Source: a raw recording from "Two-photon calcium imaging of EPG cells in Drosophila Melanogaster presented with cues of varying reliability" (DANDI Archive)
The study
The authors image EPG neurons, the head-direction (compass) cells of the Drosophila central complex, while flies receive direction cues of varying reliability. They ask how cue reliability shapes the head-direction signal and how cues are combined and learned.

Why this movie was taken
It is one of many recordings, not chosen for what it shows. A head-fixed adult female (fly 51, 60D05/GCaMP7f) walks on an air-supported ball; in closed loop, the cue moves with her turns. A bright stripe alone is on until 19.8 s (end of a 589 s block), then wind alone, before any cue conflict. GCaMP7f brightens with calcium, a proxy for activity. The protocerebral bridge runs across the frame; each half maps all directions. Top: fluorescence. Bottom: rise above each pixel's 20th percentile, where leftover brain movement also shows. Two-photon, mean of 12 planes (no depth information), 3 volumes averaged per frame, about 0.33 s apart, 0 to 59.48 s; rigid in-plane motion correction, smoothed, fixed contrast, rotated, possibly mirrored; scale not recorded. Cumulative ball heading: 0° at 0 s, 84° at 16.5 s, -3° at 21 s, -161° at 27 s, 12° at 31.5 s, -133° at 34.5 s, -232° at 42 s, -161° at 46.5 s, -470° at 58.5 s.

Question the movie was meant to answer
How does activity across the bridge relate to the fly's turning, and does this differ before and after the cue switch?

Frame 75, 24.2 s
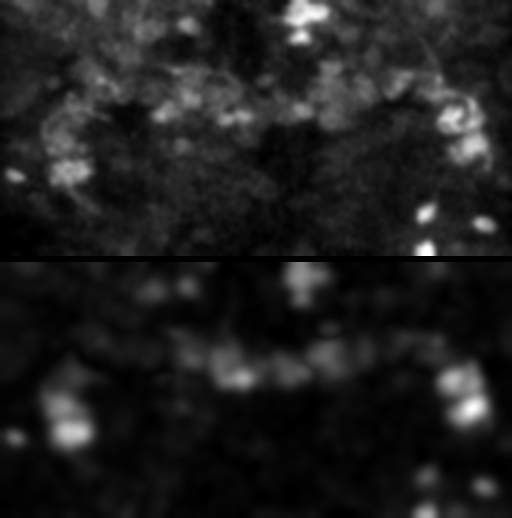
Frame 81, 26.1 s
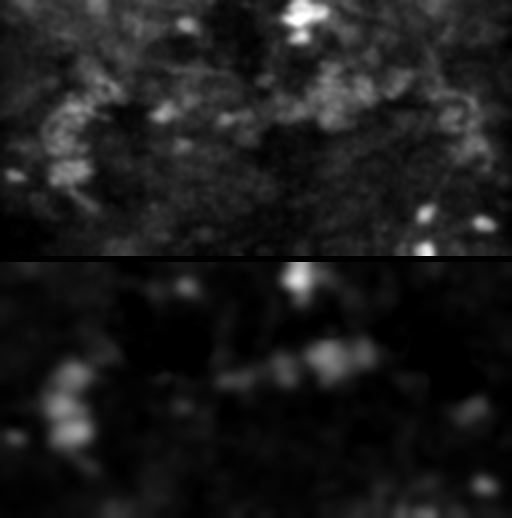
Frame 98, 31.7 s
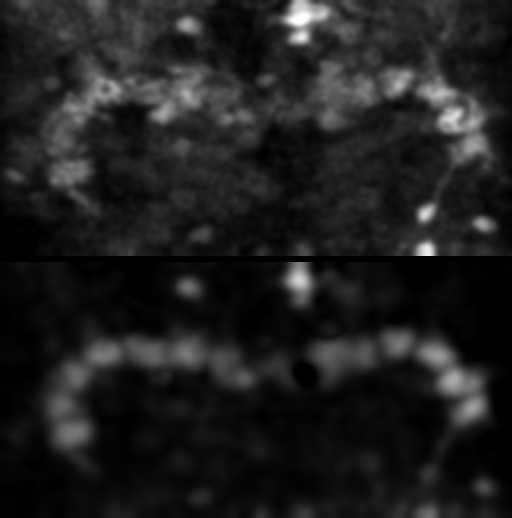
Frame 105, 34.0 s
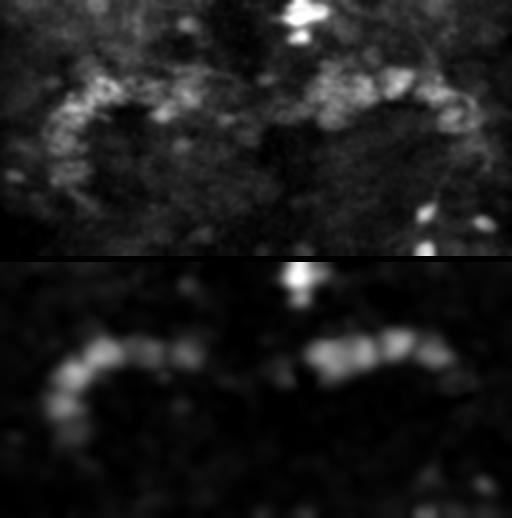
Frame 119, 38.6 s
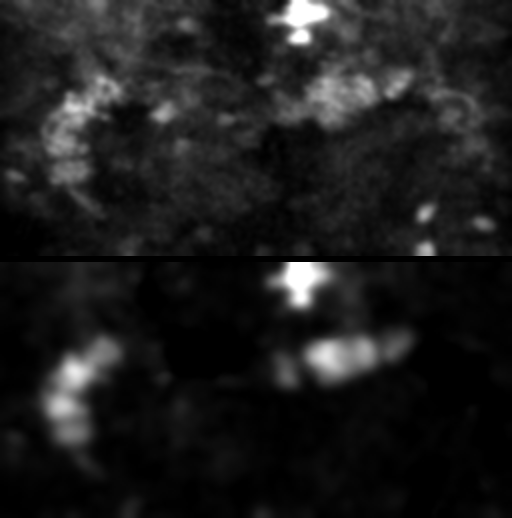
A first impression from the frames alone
Direction coding nearly disappears for a moment as almost every glomerulus becomes active at once. Seen: the bump starts to move at 30.7-31.4 s. By 31.7 s calcium lies along almost both halves with no clear peak, the 32.0 s frame is still nearly continuous, and direction selectivity returns by 34.0 s. Heading is -120° at 30 s, 12° at 31.5 s, -64° at 33 s and -133° at 34.5 s. Known: recurrent inhibition normally keeps one bump on the ring. Inference: a fast out-and-back turn smeared by GCaMP7f decay and three-volume averaging is the simplest reading. However, the return shows no travelling peak, and the old site is already favoured at 32.0 s, so a brief loss of inhibition or an arousal burst remains possible.

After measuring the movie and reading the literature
Fast compass sweep leaves a bridge-wide calcium trail
In one event in one fly, the compass cells seem for about a second to light up everywhere at once, but the glomeruli brighten one after another, so this is most likely an ordinary activity bump sweeping round its circle faster than the calcium signal fades.

Limits first: this is one event in one fly. The decisive tests, single volumes (0.11 s) and full-rate ball yaw, could not be run, and no inhibitory neuron was recorded. The cause of the sweep is therefore inferred.

The fly's compass is one bump of EPG activity drawn twice along the protocerebral bridge. At 31.7-32.4 s it nearly dissolves into a continuous band. That is real: single-bump fits at frames 98-100 are the three worst of 183 (R2 0.55-0.60, median 0.95), the image is still (0.3 px or less), and total calcium is within the clip's range.

But the glomeruli did not become active at once. Raw brightening runs in order along both halves over frames 95-99. The left half alone predicts the right half's onset to within one frame for 6 of 7 ROIs. I simulated a uniform burst, a jump and a sweep through the same three-volume averaging and noise. The order score was 0.25, 0.50 and 0.85 (medians); the data give 0.82. A sweeping bump with decay also fits better, with fewer parameters, at decay of 0.5-0.9 per frame. It loses at 0.3-0.4, faster than the falls seen in the clip. The first reader's 'simplest reading', smearing by indicator decay and averaging, holds for the onset; loss of inhibition is not supported. The broad profile is thus largely produced by the indicator together with averaging in making the movie: averaging alone spans only 0.33 s, whereas the trail lasts over a second.

Repeats are few. Two other moves in this movie (24 and 53-54 s) and 1 of 5 other movies (033) pass the same order test. Movie 027 is broad yet fails it, 025 gives opposite directions in the two halves, and 026 and 018 were not testable. So I do not claim that all broad moments are sweeps.

Heading supports a turn up to 31.5 s only. After that, onward and out-and-back paths fit equally well. One heading sample at 33.0 s is about 100 deg off the bump, recovering by 34.5 s. This may be a brief slip or an unsampled turn; I give the slip 7%.

The source paper discards poorly fitted time points. The nearest paper opened, PMC5440168, reports flat bump width up to 150 deg/s in averages. What is left is a technical caution: a broad bump in a fast move need not mean uncertainty or disinhibition.

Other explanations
- Uniform burst or brief loss of inhibition alone: about 3%. Needs simultaneous onset; order R 0.82 against a 95th percentile of 0.45 in simulated bursts. Delta7 or other inhibitory cells were not recorded.
- Jump (old site fades, new site rises): about 4% for the onset; simulated 95th percentile 0.65. A jump between frames 98 and 99 (idx 3.7 to about 2) cannot be excluded.
- Arousal or turn-related gain added to a moving bump: about 15% as a contributor. Fitted input is highest at frame 98 (0.72-0.73 vs 0.42-0.50 before at g = 0.65). EPG amplitude rising with rotational speed is known (PMC9729112).
- Out-and-back against onward rotation after frame 98: undecided, SSE 0.365 vs 0.362 at g = 0.7.
- Motion, focus or display artefact: below 2%.

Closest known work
- PMC5440168 (Turner-Evans 2017; passages opened), nearest: EPG and P-EN bumps against rotational velocity in bridge and ellipsoid body. Same: the bump moves in turns. Different: binned averages up to 120-150 deg/s, with flat normalised width; no single faster sweep trailing round the ring. Left as new: only one worked example of the trail, a technical point.
- PMC9729112 (passages opened): EPG amplitude rises with rotational speed up to 100 deg/s. Different: no loss of selectivity.
- PMC9286743 (model; passages opened): smooth transitions against jumps, and speed limits. Different: simulated.
- PMC12321575 (source; passages opened): poor-fit points discarded; no turn-linked account found.

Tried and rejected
- Uniform-burst models: rejected for the onset.
- My earlier statement that 027 shows a stepwise path: withdrawn; it fails the order test (R 0.32, p = 0.60).
- Separating one-way from out-and-back: failed, equal SSE.
- Vector strength against 1.5 s heading rate in other movies: no relation (rho 0.00-0.18), so the link to turning is not shown there. Heading is coarse and registration approximate.
- Vector strength against bump travel in the main movie (rho -0.72): not used as evidence, because both come from the same fluorescence and frames are autocorrelated.

